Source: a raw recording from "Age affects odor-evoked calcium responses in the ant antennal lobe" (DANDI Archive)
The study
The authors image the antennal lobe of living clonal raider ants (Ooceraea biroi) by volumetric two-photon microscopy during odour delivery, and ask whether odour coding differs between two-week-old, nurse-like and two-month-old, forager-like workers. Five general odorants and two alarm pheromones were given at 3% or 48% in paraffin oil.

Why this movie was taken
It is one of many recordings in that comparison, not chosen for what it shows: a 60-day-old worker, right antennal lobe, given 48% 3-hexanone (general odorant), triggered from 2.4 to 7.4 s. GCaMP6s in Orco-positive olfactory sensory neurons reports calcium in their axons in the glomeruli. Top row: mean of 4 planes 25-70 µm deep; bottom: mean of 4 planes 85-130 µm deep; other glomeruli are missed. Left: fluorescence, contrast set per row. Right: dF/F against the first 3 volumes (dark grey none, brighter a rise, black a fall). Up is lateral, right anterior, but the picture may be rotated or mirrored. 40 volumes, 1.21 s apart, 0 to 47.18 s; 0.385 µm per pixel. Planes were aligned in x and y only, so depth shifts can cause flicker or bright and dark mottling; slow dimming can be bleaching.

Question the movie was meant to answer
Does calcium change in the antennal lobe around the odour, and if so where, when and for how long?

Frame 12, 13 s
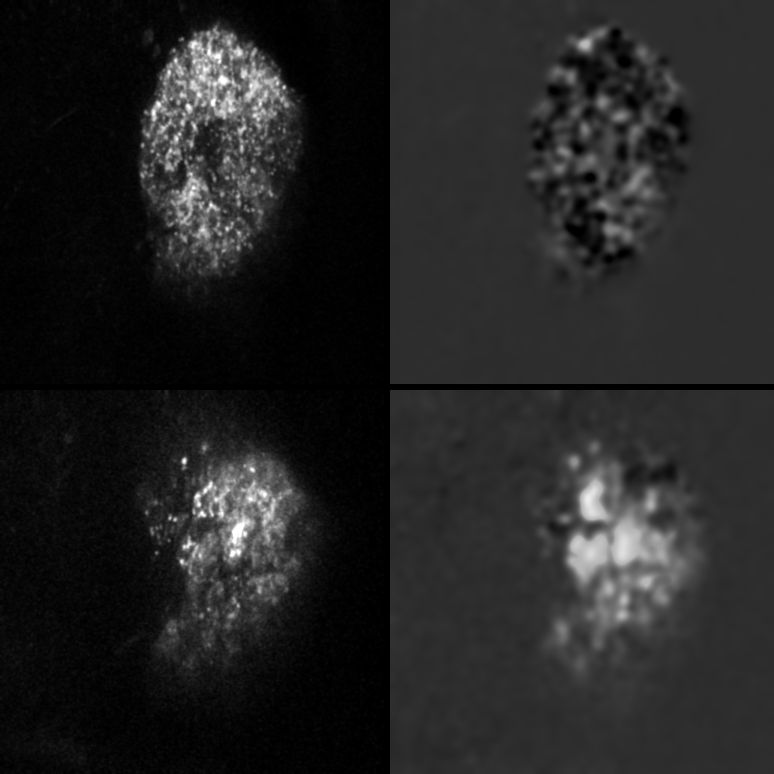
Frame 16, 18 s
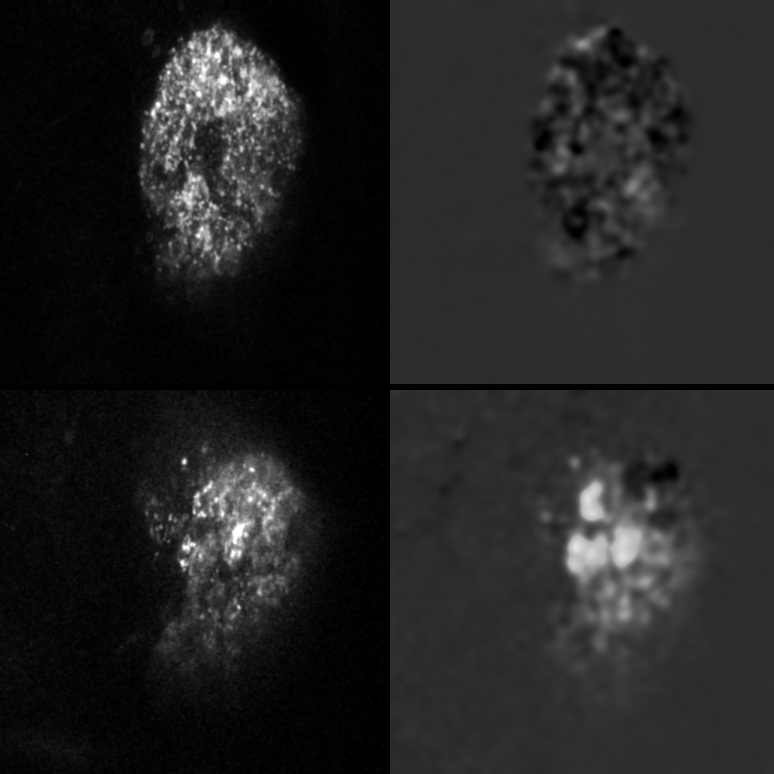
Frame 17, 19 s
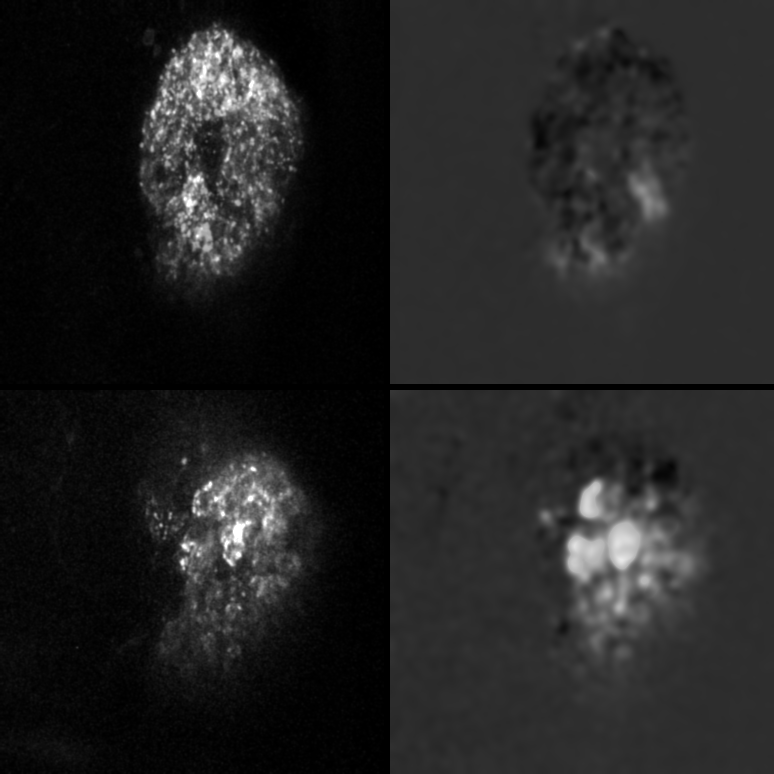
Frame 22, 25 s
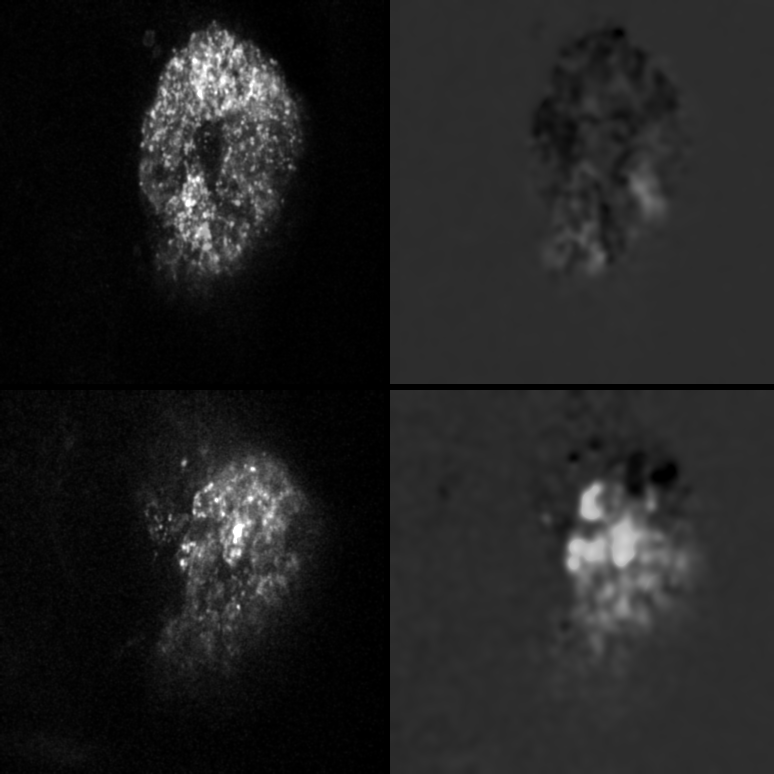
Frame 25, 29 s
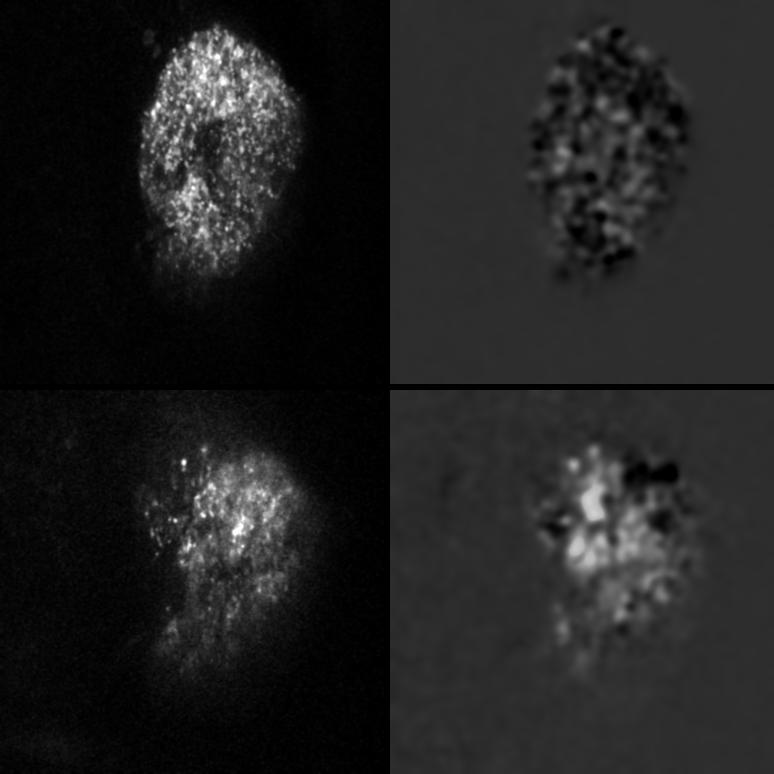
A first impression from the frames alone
Delayed glomerulus that keeps loading after the trigger closes while its touching neighbours decline. Frames: at 8 s the late-joining patch is a single diagonal body. By 12-13 s it has a second lobe, which stays bright to 18 s while the main body and flank patch ease, and barely changes through the depth change at 18-19 s. The notes put its peak about 8 s after its neighbours. Known: in flies, GABA from local neurons inhibits sensory terminals presynaptically. Inference: a receptor with slow kinetics is the simple reading. A less obvious one is that strongly driven neighbours first suppress these terminals and release them as their own input falls, so the delay would arise inside the lobe.

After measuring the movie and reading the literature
One slow odour-responding patch among fast neighbours
In one recording from one ant given a strong puff of 3-hexanone, a small patch of smell-nerve endings brightened about 4 s later than three nearby patches, but the only repeat we could check in the same ant did not clearly show this, and the cause is untested.

First, the limits. This is one patch in one recording; the delay is clear in 0 of 1 same-ant repeat, and the axial registration that would settle depth could not be run. The deep panel averages four planes 15 um apart, so 'touching' is true in projection only, and the patch may combine structures at different depths.

What is seen: after 48% 3-hexanone, three strong patches of sensory axons (crescent, centre, main body) reach half their rise at 6.7-7.1 s and peak around 8.5-12 s. A smaller patch (~56 um2) on the main body's outer edge is near zero at 7.3 s, half-risen at 11.2 s and maximal at 16.9 s. At 18.2 s it is at 96% of its peak, the others at 65-81%. Bright beads appear there in raw fluorescence. All 105 placements of the region rise between f10 and f15; 2 of 105 do on the main body.

Could depth do this? The brain shifts at 9.7 s, as the patch appears, and returns at 19.4 s. Yet the patch doubles between f10 and f15 while non-responding texture is stable (r 0.94), and a matched pair f8 and f15 (r 0.92) gives 0.16 and 1.77 while the main body falls from 1.66 to 1.50. So depth alone is unlikely to explain the lateness. It can still inflate the amplitude: the spot is about twice as bright at baseline in the ant's other recordings, and the lower half fades with depth.

The repeat speaks against a fixed property. There the side edge reaches half-rise at f7, as does the centre, and peaks at f13 against f15; one side spot is later at half-rise but only 0.23 high, and a depth jump at f6 confounds all of it. The pheromone drives no clear response at the spot in the same ant. In other ants the patch could not be identified.

Cause is untested. A slow filter of the neighbours' time course fits (R2 0.97, one trace), so I infer slow or weakly driven sensory neurons or slow terminal calcium. Inhibition and release fits less well: loading begins with the neighbours near maximum, and its steepest step goes with a 0.05 fall in their normalised mean. By its peak, however, crescent and centre have lost about a quarter, so a slow or threshold form stays possible. With a 3.6 s lag to first response, odour may persist to about 11 s.

The source paper's text does not report it; its timing remark concerns PGb. Delayed responses in locust receptor neurons and varied peak times in ant projection neurons are the nearest known results. What is left is a single unreplicated instance in ant sensory axons.

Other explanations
1. Depth and plane averaging account for much of the apparent lateness or size (~35%).
For: state shift at f9 as the lobe appears; dim baseline relative to the ant's other movies; lower half follows depth; repeat lacks a clear lag. The panel averages 4 planes 15 um apart, so structures at different depths can be merged.
Against: matched frames and the rise within one state. In rec_16040896 excursions of similar size changed this spot by only -0.29 to +0.17, though its plane match is imperfect (template r ~0.4-0.7).

2. Neighbour-driven presynaptic inhibition, then release (~6%).
For: GABA acts on fly sensory terminals; by the side peak crescent and centre have fallen ~27% (main ~13%); small early values of -0.05 to -0.10.
Against: the lobe starts rising at 8.5-9.7 s with neighbours at or near maximum; its steepest step (+0.46, f9 to f10) goes with a 0.05 fall of the normalised neighbour mean; the early dip is within depth-related change. A slow or threshold form is not excluded.

3. Spill from the main body (~3%). Opposite slopes from f9 to f15 reject simple mixing.

Rival 1 can inflate a genuine slow response, so it is not exclusive.

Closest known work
Nearest opened papers: PMC9925048 and PMC2841603.
- PMC9925048 (opened, passages): locust receptor neurons have a 'delayed' motif with a slower rise. Same idea at sensory level; differs in species, spikes rather than calcium, and 1-4 s pulses.
- PMC2841603 (opened, passages): glomeruli of the ant Camponotus differ in time to peak, some peaking several hundred ms after a 1 s stimulus ends. Same phenomenon in ants, but in projection neurons and far shorter.
Left as new: one instance, at sensory axon level in a clonal raider ant, lagging by seconds.
- PMC11265976 (opened): same data; slower decline of 3-hexanone in PGb of old ants, no late onset.
- PMC5960692 (opened, passages): fly receptor axon calcium falls into on, off and prolonged classes; no comparable late peak in the passages read.
- PMC6581506 (opened, passages): fly receptor terminal calcium stays sustained; a GABA-A blocker enlarged it.
- PMC4994068 (opened, passages): GABA receptors on fly sensory terminals sharpen strong-odour responses.
- PMC10334690 (Hart et al. 2023): not in the open collection, not read; may contain it.

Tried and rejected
- Repeated frames and saturation: no identical frames; some saturated pixels in every frame, not mapped to this patch.
- Depth shift as the whole explanation: rejected by matched frames, kept as contributor.
- Spill from the main body: rejected, opposite slopes.
- Same-ant repeat, all mapped regions: side edge half-rise f7, peak f13; lower side half f8, peak f11; side spot half f9, peak f12 but only 0.23; centre half f7, peak f15; crescent half f8; flank half f14. So the side does not peak after the centre, the centre itself is slow there, and the side spot's later half-rise is too weak and depth-confounded to count.
- Late rim pixels of the central body (~f17): coincide with the depth change, not counted.
- (230,215) in rec_16047925, late peak f17: isolated flicker after an early peak at f9, not a replicate.
- Slow cluster in rec_16043107 (y170, x188): climbs to f34, pheromone, treated as drift.
- Half-rise spread in rec_16037068 (6.5-10.2 s, 5th-95th percentile) is pixelwise, not glomeruli; rec_16047925 shows almost none (6.6-7.8 s).
- Not done: axial registration, single planes, 3% dose, third repeat.

